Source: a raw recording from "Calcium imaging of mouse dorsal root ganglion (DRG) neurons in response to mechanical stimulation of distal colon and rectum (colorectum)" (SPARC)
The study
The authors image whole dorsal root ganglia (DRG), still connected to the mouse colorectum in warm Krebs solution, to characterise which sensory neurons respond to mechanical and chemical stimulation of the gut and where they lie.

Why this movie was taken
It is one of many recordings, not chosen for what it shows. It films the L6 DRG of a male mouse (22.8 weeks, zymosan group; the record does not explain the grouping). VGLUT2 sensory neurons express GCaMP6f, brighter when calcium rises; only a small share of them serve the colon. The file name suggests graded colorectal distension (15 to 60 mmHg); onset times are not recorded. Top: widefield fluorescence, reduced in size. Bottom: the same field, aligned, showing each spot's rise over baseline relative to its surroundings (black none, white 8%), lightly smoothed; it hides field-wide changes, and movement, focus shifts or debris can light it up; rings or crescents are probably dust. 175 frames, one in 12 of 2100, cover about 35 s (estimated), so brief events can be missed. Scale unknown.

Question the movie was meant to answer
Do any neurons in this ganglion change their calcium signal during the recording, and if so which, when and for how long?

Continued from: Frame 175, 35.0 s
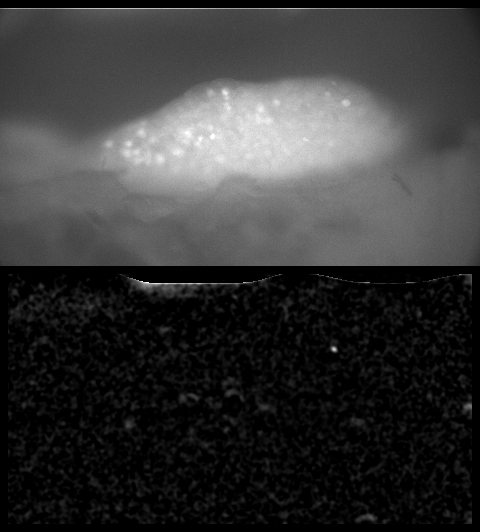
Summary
VGLUT2 sensory neurons in this ganglion carry signals from peripheral endings to the spinal cord. Spikes invading the soma open calcium channels, so GCaMP6f brightens; when spiking slows, calcium is cleared over seconds. Most somata stayed quiet while seven rose above baseline in staggered episodes. The cluster-edge and mid-ganglion neurons were raised from 0.0 s: the first declined slowly from about 5.5 s to baseline by about 22 s, the second was high until about 15 s and gone by 21 s. The mid-ganglion neuron's neighbour was active at about 6–13 s, again at about 15.5–29.5 s, and briefly at 34.4 s. The upper-margin neuron (about 4–12 and 20.5–29 s) and the tapered-end neuron (about 4–12 and 21.5–30 s) rose and fell nearly together. The blunt-end neuron (the "sixth") was active from 16.3 to about 20 s, then from 22 s to the end. A seventh neuron flickered at about 22 s and was strong at about 25.7–30.5 s.

The ganglion was also displaced four times for about 5 s each (about 5–10, 12–16.6, 18.3–23.2 and 24.9–29.7 s), further each time. Another recording of the same ganglion also labelled distension shows the same timetable, and a mucosal-flow recording does not. The laboratory's published protocol uses 5 s steps of 15, 30, 45 and 60 mmHg (PMC6513768), so these are very probably the distension steps.

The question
Yes: seven neurons clearly change their calcium, at the times above. The best evidence is compact signals over somata that appear and vanish independently. The adjacent mid-ganglion pair changes in opposite directions at 16.7–18.7 s, the blunt-end, upper-margin and neighbour cells are high together at 23.1 s, the seventh is strong at 27.6 s, and only the blunt-end neuron remains clear at 35.0 s. Episodes lasted roughly 4–20 s, apart from the last brief flash. Tapered-end activity during the largest displacement is less certain because of movement. Whether distension drives these cells is only partly answered. Two were raised and two rising before the first displacement, and the blunt-end cell stayed active after the last. The seventh neuron's main episode tracks the largest displacement most closely. Brief events, exact pressures and colonic identity remain unresolved.

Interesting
1. Several responders were nearly invisible at rest, while most steadily bright somata stayed silent. Bright cells may express more sensor, have high resting calcium or be unhealthy. I am fairly sure of the pattern, but relative scaling and depth could bias it. A potassium pulse with a viability dye would test whether bright cells can respond.

2. The upper-margin and tapered-end neurons shared two episodes, starting and fading within a few seconds of each other, although they lie well apart. This could be a common peripheral input or chance between slow bursts. In the mucosal-flow recording the tapered-end neuron is active again while the upper-margin one is not, which weakens a fixed link. Elsewhere, lidocaine on the nerve has silenced spontaneous DRG activity in an inflamed-paw model (PMC11017743); blocking the pelvic nerve here, and comparing with untreated mice, would show what arises in the periphery.

3. The seventh neuron flickered during the third displacement and fired strongly within a second of the fourth, easing as it ended, as a high-threshold stretch afferent might. Confidence is low: it is one event, and its position also lights up in the mucosal-flow recording, so it may respond to more than distension or fire spontaneously. Repeated distensions with synchronised pressure would test this.

